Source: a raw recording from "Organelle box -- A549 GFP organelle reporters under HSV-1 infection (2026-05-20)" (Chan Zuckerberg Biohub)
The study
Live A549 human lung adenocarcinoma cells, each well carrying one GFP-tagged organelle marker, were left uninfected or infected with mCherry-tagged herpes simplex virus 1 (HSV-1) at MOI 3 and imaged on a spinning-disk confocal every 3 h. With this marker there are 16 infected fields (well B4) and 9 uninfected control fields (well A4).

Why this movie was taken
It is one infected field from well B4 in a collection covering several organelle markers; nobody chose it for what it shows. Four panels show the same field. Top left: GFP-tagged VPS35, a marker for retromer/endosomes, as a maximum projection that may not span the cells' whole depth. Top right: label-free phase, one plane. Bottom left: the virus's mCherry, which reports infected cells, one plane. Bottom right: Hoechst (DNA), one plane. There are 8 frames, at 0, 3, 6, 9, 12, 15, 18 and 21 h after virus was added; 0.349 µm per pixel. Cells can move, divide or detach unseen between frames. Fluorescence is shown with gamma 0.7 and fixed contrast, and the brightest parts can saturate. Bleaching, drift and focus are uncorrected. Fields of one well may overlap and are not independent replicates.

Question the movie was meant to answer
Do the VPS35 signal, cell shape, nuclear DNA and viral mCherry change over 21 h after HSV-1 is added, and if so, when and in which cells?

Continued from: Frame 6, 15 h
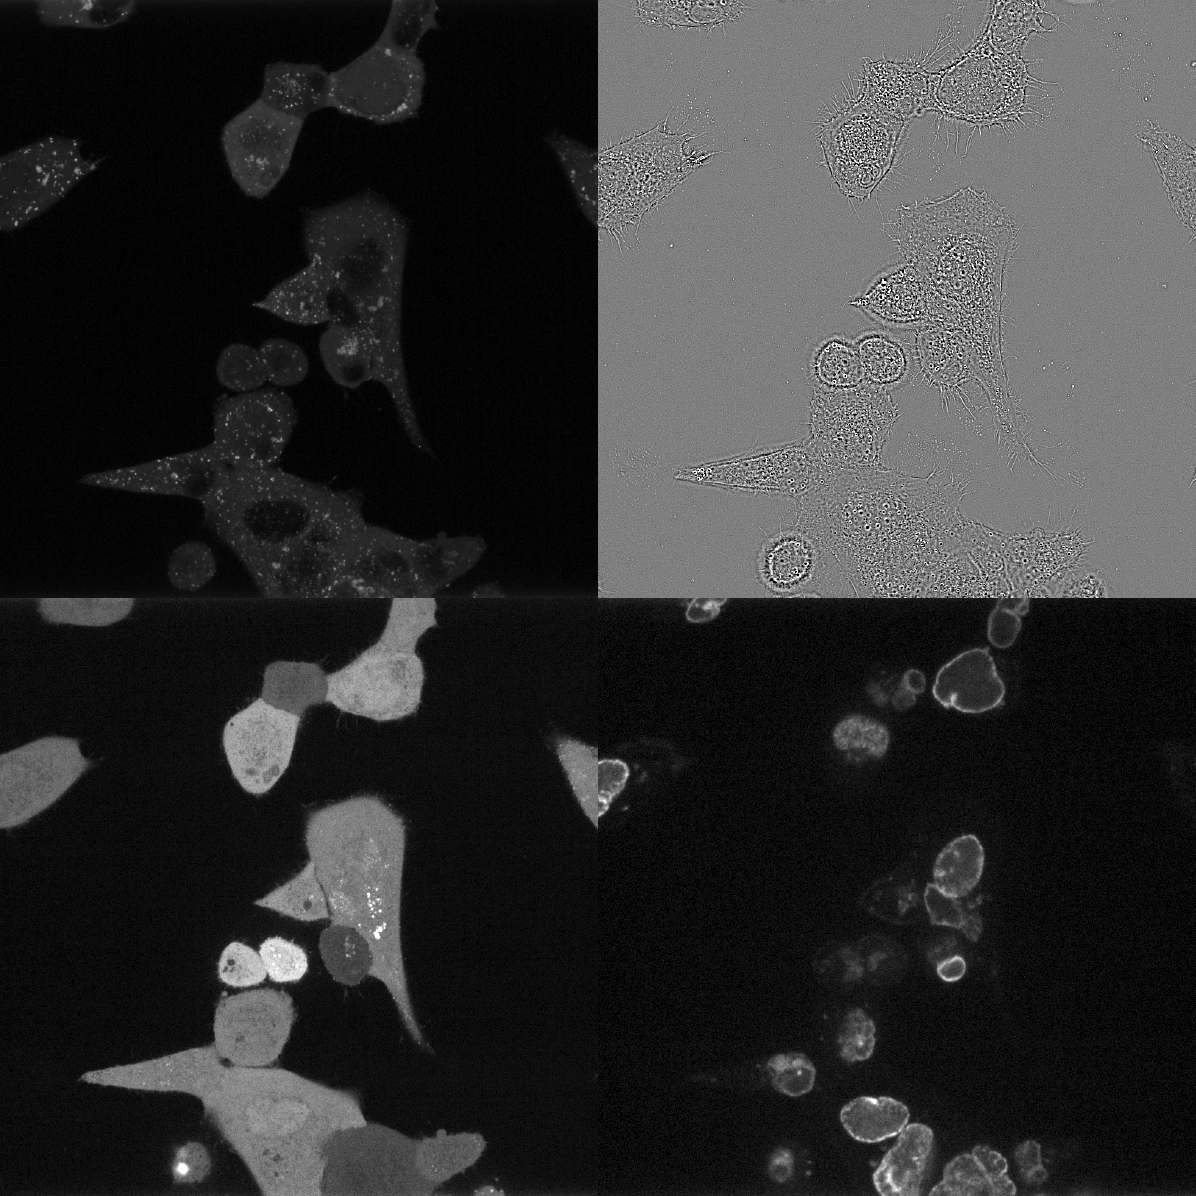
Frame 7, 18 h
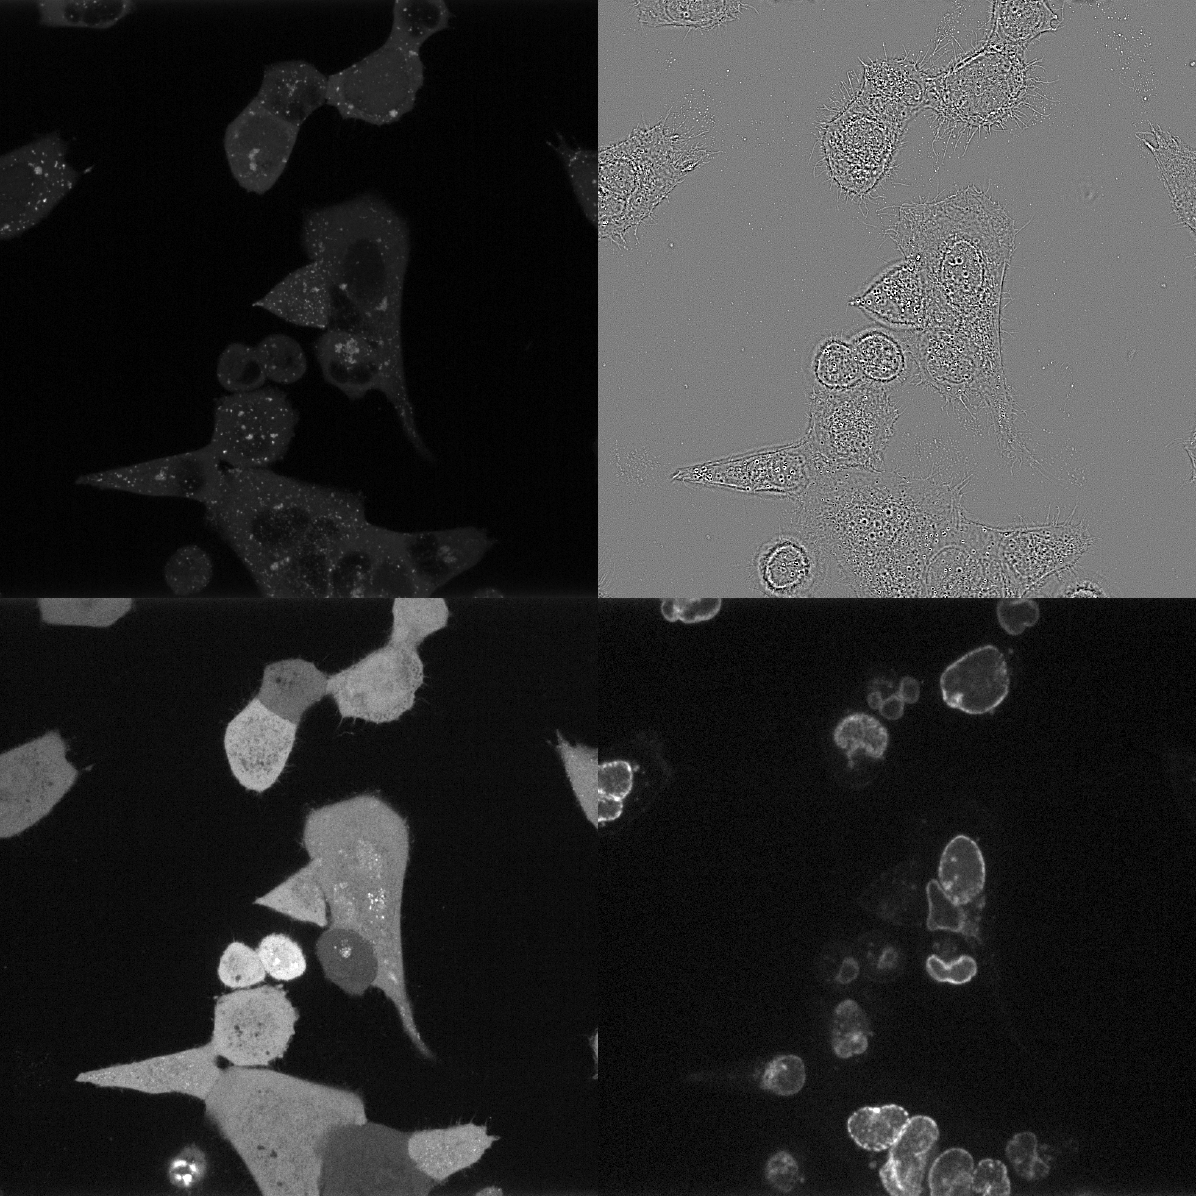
Viral expression is now approaching a plateau in many cells while late starters still climb. mCherry rises clearly in the cell above the flat one, its spindle-shaped neighbour and the small cell to the flat cell's right. The elongated cell's small neighbour and the cell between the two upper cells remain weak, so lower output, not just delay, is possible.

Retromer still assembles on membranes in a strong expresser, and its endosomes there are coalescing: the upper oval cell's VPS35 patches have merged into fewer, larger ones, the biggest about twice its 15 h area (roughly 17 µm²), while its diffuse VPS35 dims. These patches sit by an indentation in its nucleus. The small neighbour's VPS35 cluster and now-compact mCherry puncta likewise lie beside its nucleus, which is bent as it was at 6 h, probably where microtubules gather endosomes. In the cell above the flat one, puncta have coarsened, suggesting endosome clustering or enlargement.

Rim-like chromatin persists, and the weak small neighbour now shows a bright rim too. The flat cell's slight nuclear mCherry excess has disappeared, through redistribution or a focus shift. The oval cell's large mCherry-excluding vacuoles have given way to many small ones, so swelling is not simply progressive, unless the plane now passes beside them.

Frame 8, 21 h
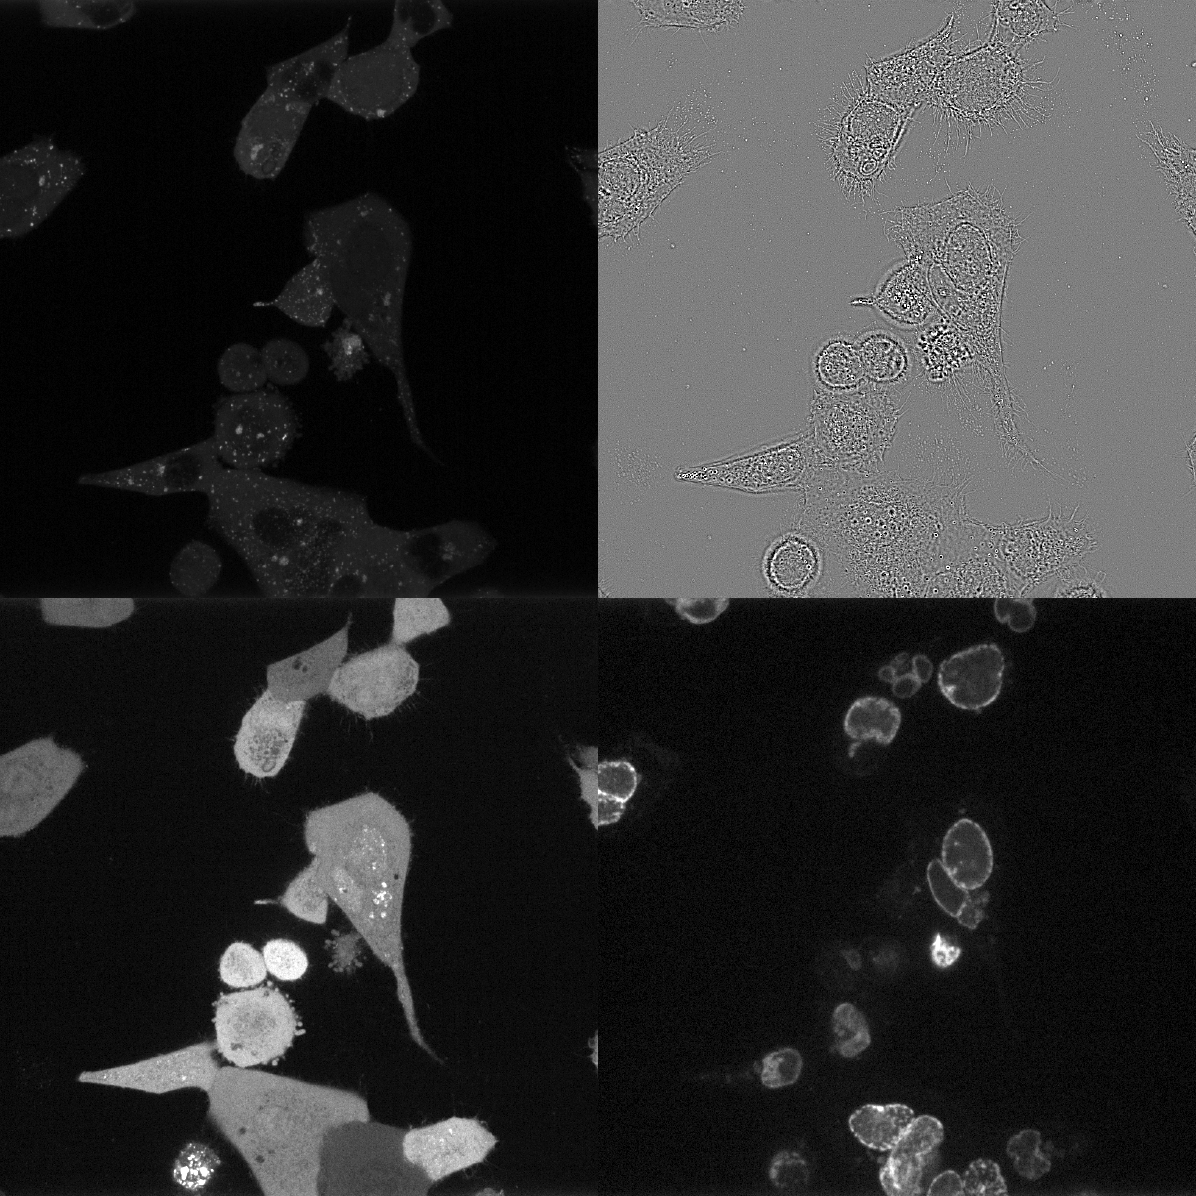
One weakly expressing cell is now dying, while the strongest expressers stay intact. The elongated cell's small neighbour has shrunk, pulled away and covered itself in blebs, and its indented nucleus has collapsed into a compact, intensely Hoechst-bright clump. This looks like apoptosis, though no death marker was used. HSV-1 is known to block apoptosis with several of its own proteins, so low viral output may have left this cell unprotected; other weak cells survive, so that is a guess. Its VPS35 remains concentrated in the shrunken body.

mCherry rises further in the cell above the flat one, whose edge now bears small blebs while its nucleus stays uncondensed. The weak cell between the upper two spreads into a pointed process, whereas the triangular cell rounds up, leaving a thin tail.

The oval cell's vacuoles have enlarged again, so swelling fluctuates. The elongated cell's mCherry puncta coarsen as its VPS35 puncta become sparse, possibly retromer release or dimming; other positive cells keep theirs. Rim-like chromatin persists.

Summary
HSV-1 converts these A549 cells unevenly, while retromer continues to assemble on endosomes in many of them. At 0 h the cells are spread, VPS35 marks scattered endosomes and a cytosolic pool, and no viral mCherry is visible. By 3 h the cells cover a third less area and have partly separated, when only one cell carries a trace of mCherry; by 6 h the area is halved. mCherry is patchy at 6 h, rises steeply at 9 h and reaches nearly all cells by 12 h. Many early expressers level off from about 15 h, while late starters climb through 21 h. Hoechst shifts to nuclear rims, first in the flat cell at 6 h, in more cells at 9 h and widely from 12 h, probably because viral replication compartments push chromatin outward. VPS35 puncta become sparser during the contraction, by 6 to 9 h, and from 12 h gather into fewer, larger patches in some cells; one strong expresser keeps such patches to the end. Shape changes also reverse: some contracted cells spread again. At 21 h a weak expresser is blebbing with condensed chromatin, while the strongest expressers stay intact.

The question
The movie answers much of it when set beside other fields. mCherry clearly changes: absent at 0 h, a trace in one cell at 3 h, patchy at 6 h, nearly universal at 12 h, still weak at 21 h in a few cells, including one beside the large flat cell. Three uninfected fields stay without mCherry. Shape changes by 3 h, without tracking mCherry strictly; the uninfected fields spread instead, and two other infected fields contract, so the virus is the likely cause, though each condition is one well. Chromatin rims are clear by 12 h and strongest in the large upper cell at 15 h, though a single plane makes tilted or raised nuclei ambiguous. VPS35 brightness alone misleads: uninfected cells also lose 17 to 28% of their median signal, against 44% here. Puncta density relative to cell brightness is more telling: it falls by about 30% here, and similarly in two other infected fields, but stays level without virus. Thicker, rounded cells in a projection could still contribute. VPS35 also loses its exclusion from some infected nuclei, notably the large upper one from 12 h, but not clearly from the flat cell's.

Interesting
1. Two neighbours may have fused. At 6 h faint mCherry fills only the upper cell of the column; by 9 h equal mCherry runs through the lower cell's territory, and from 12 h one body clearly holds two adjoining nuclei. This could be virus-induced fusion, but one cell may have crawled over another, or the lower cell may have switched on independently. Low to moderate confidence. Test with a membrane dye, frequent imaging and mixed cells carrying different cytosolic labels.

2. The dying cell was a weak expresser. Low viral output may have left it poorly protected against apoptosis, which HSV-1 is known to oppose with several proteins [PMC4859980]. The apoptotic form is fairly convincing; the link to expression rests on one cell. Test with a live caspase reporter and per-cell mCherry histories across fields, including controls.

3. Bright mCherry puncta coarsen in the elongated cell, and an intense body in the round cell at the lower left at 15 h becomes many by 21 h. They could be viral assemblies or tagged protein in lysosomes; uninfected fields show none, which argues against ordinary autofluorescence, and most do not coincide with VPS35. The coarsening is clear, its cause uncertain. Test with capsid and LAMP1 labelling, plus an infection with untagged virus.

